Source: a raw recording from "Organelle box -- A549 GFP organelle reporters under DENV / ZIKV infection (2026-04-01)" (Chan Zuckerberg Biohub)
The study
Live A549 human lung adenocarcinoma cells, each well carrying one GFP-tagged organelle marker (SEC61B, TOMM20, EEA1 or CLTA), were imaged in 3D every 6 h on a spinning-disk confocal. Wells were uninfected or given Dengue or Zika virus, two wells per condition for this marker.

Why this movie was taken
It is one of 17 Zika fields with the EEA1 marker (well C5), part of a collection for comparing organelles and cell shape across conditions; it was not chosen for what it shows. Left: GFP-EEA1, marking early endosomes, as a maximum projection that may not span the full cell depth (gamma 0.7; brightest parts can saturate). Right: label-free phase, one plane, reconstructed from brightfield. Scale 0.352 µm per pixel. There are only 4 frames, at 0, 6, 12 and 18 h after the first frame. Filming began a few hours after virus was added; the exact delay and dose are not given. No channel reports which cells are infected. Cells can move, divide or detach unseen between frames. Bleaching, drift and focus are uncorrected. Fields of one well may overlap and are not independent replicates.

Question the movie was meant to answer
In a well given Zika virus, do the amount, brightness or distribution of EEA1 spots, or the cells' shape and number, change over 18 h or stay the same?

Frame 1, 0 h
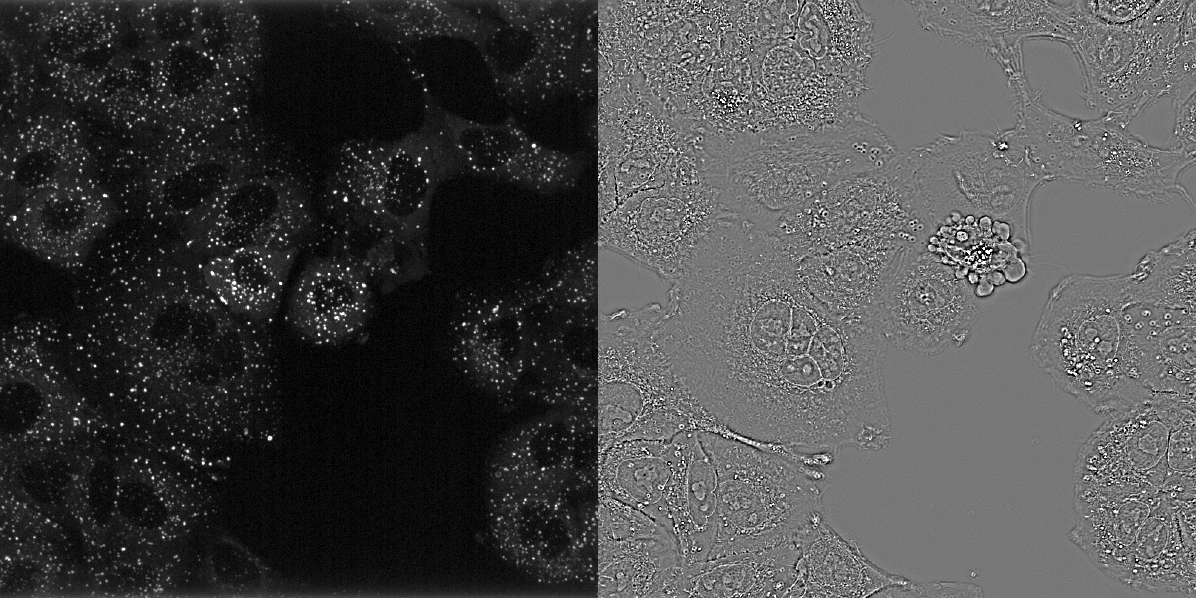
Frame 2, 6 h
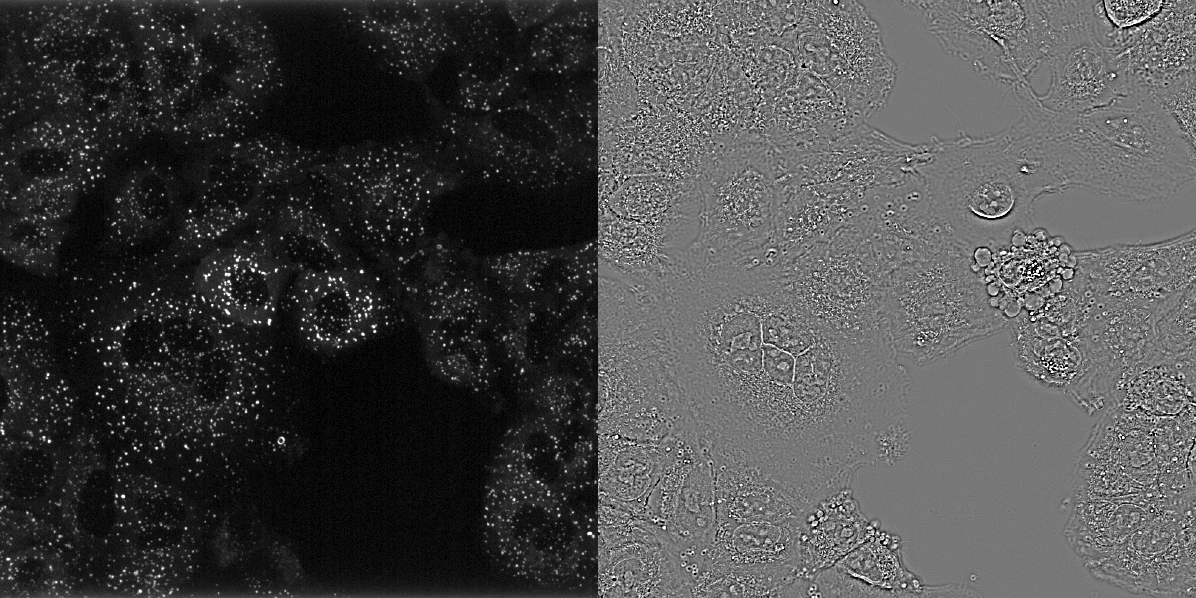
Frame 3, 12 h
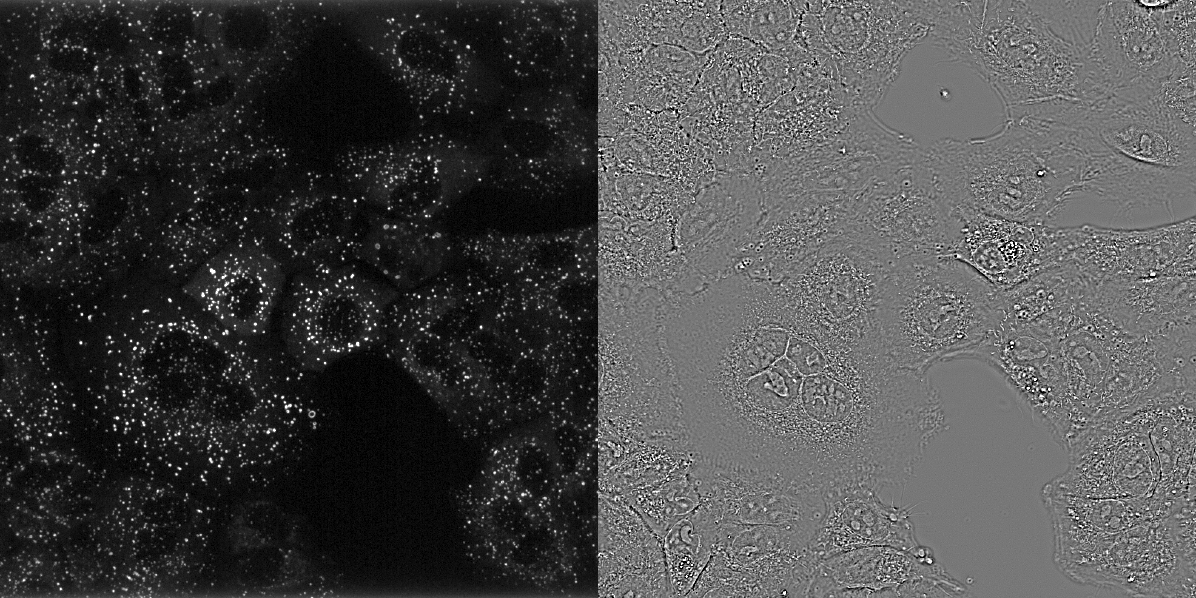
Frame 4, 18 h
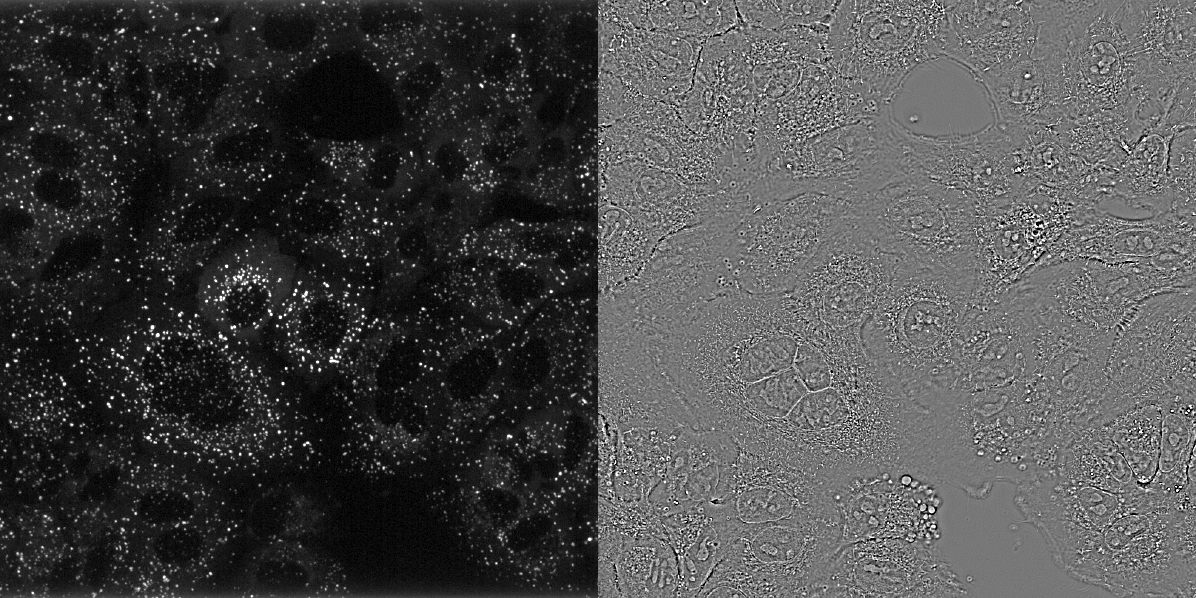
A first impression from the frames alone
A ruffled margin patch coincides with a bright EEA1 spot, then rings, and is no longer evident once neighbours arrive. Seen: in phase a small ruffled patch lies on this margin at 0, 6 and 12 h. EEA1 shows a bright spot there at 0 h, a ring about 2 µm wide at 6 h, and a ring with smaller signals beside it at 12 h. At 18 h neighbours have covered the bare ground and neither patch nor ring is evident. Established: ruffles can form macropinosomes, which acquire EEA1 through PI3P. Inference: this may be a long-lived site of macropinocytosis that forms new vesicles repeatedly and shuts down on cell contact. A vesicle seen at 6 h intervals is unlikely to be the same one, so persistence of the site would be the notable part.

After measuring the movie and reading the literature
Large endosome rings near ruffling cell edges
One cell's ruffling free edge has an unusually large, bright endosome in or just behind it at three time points 6 h apart, which looks like ordinary uptake of fluid in big vesicles; the same pairing appears in an uninfected well, and neither a lasting uptake site nor a shut-off on contact is shown.

The claims that matter most here, a lasting site of macropinocytosis that shuts off on contact, need a fluid tracer, an actin or membrane marker and fast imaging. None exists, so both stay untested. What can be checked is whether the structures are there and how unusual they are.

They are there. At 0, 6 and 12 h a textured patch lies on the free lower-right margin of one multinucleated cell and moves outward as the edge advances. At 0 h it holds a bright object of about 1.5 µm with a slightly dim centre. At 6 h a 2.1 µm EEA1 ring, the strongest in 24 frames, sits at its inner side. At 12 h a 1.8 µm ring lies 8.6 µm behind a fainter patch. At 18 h neither is seen, and the site is about 30 µm from bare ground. Drift and display do not explain the rings. Because GFP is projected and phase is one plane, the overlap is in plan view only.

The pairing is not tied to Zika: two rings in an uninfected well also lie at ruffle patches. In all, 4 of 5 clear rings are within 10 µm of a patch, against 4 of 15 when compared with patches from other frames. But these rings come from two movies, 11-34% of ordinary spots at matched depth are also within 10.6 µm of a patch, and 15 of 18 hand-picked patches have no detected ring. The association is modest.

The best reading is ordinary macropinocytosis, about 70% likely. Ruffles closing into vesicles that gain EEA1 is established (PMC4179697; PMC8590015), and cups of 0.4-2.9 µm span this size (PMC8236918). One vacuole drifting inward, engulfed debris, or chance remain possible.

Persistence rests on one margin. Elsewhere few patches recur: 5 of 16 had any candidate nearby 6 h later, two of them this site, and one free corner in another Zika field stayed textured for 18 h without a ring. Persistent texture therefore need not mean repeated uptake. Contact shut-off also rests on one event; an uninfected ring vanished within 6 h while its margin stayed free, although another uninfected site was lost as cells filled in.

I found no report of a 12 h EEA1-marked site or of contact shut-off, but the searches covered titles and abstracts only. The finding is a neat view of a known process. Imaging every 30-60 s with fluorescent dextran would settle the rest.

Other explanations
1. One slow-maturing vacuole staying in this margin (about 15%). For: one dominant object per frame, lying progressively farther behind the patch centre (1.8, 4.7, 8.6 µm), as a single vesicle moving inward would; the review PMC4179697 says EGF-induced macropinosomes in A431 cells never mature to fuse with lysosomes. Against: about 14 µm displacement between 6 and 12 h (from the coordinates), but the margin moved too, so not excluded. This is still a macropinosome, so it overlaps the best explanation and competes mainly with repeated formation.
2. Engulfed debris or a bleb (about 12%). For: dying, blebbing cells in the field; the perinuclear ring in ZIKV2_0 overlies a phase-dense round body. Against: no phase-dense body is visible inside the 12 h ring.
3. Chance overlap of rare large endosomes with ruffles (about 12%). For: the looser depth-matched shares of 11-34%, few rings. Against: 4 of 5 in own frames versus 4 of 15 in shuffled frames.
4. Endosomes enlarged by GFP-EEA1 expression (about 5% as sole cause). Against: only five clear rings in 24 frames. Expression level was not tested.
5. Zika-induced (under 5%). Against: uninfected examples.
6. Display artefact for the rings (under 2%); projection could still exaggerate ring-ruffle overlap.

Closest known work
Nearest: PMC8590015 (opened, passages). Live RPE1 cells: macropinosomes form from ruffles, then acquire APPL1 before EEA1 and take on endosomal identity. Same: large hollow endosomal vesicles by ruffling edges. Differs: fast imaging, other cell line, Phafin2 and 2xFYVE markers. Left as new: only an A549 example with GFP-EEA1 at 6 h spacing, and an unproved hint of site persistence.
PMC4179697 (opened, passages): review; EEA1 recruited to macropinosomes through PI3P; A431 macropinosomes never fuse with lysosomes. Same marker logic; no site persistence in the passages read.
PMC8236918 (opened, passages): cup-like structures 0.4-2.9 µm, with RAB5A and 70 kDa dextran. Same size range; other cells and markers.
PMC8355319 (opened, passages): areas of raised PI3K activity have denser ruffles and more chance of macropinosomes; no hours-long site in the passages read.
PMC5813501 (opened, passages): PIP3 patches organise cups and last for the ruffle's lifetime.
PMC4973667 (opened, passages): virus-EEA1 colocalisation in HeLa peaks by 15 min then falls; suggests turnover within 6 h, in another system.
PMC2966440 (opened): no EEA1 match.
PMC9012786 and PMC4689489: abstracts in search only.
No report found of one EEA1-marked ruffling site over 12 h, or of shut-off on contact; searches cover titles and abstracts only.

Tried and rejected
Phase registration for drift failed (63-290 px shifts); GFP registration used. Low ring scores are mostly chance spot clusters, so detector counts were not compared between conditions. The detector also misses the 0 h object, so small rings may be undercounted. The hand-picked list missed the uninfected patch near (391,312), ranked 101st; the full list was used for distances. Persistence base rate and time-shuffle were added on review: they weaken the lasting-site claim and modestly favour the pairing. Free versus contacted margins not compared: only five rings. Dengue and remaining fields not opened (limit of five).

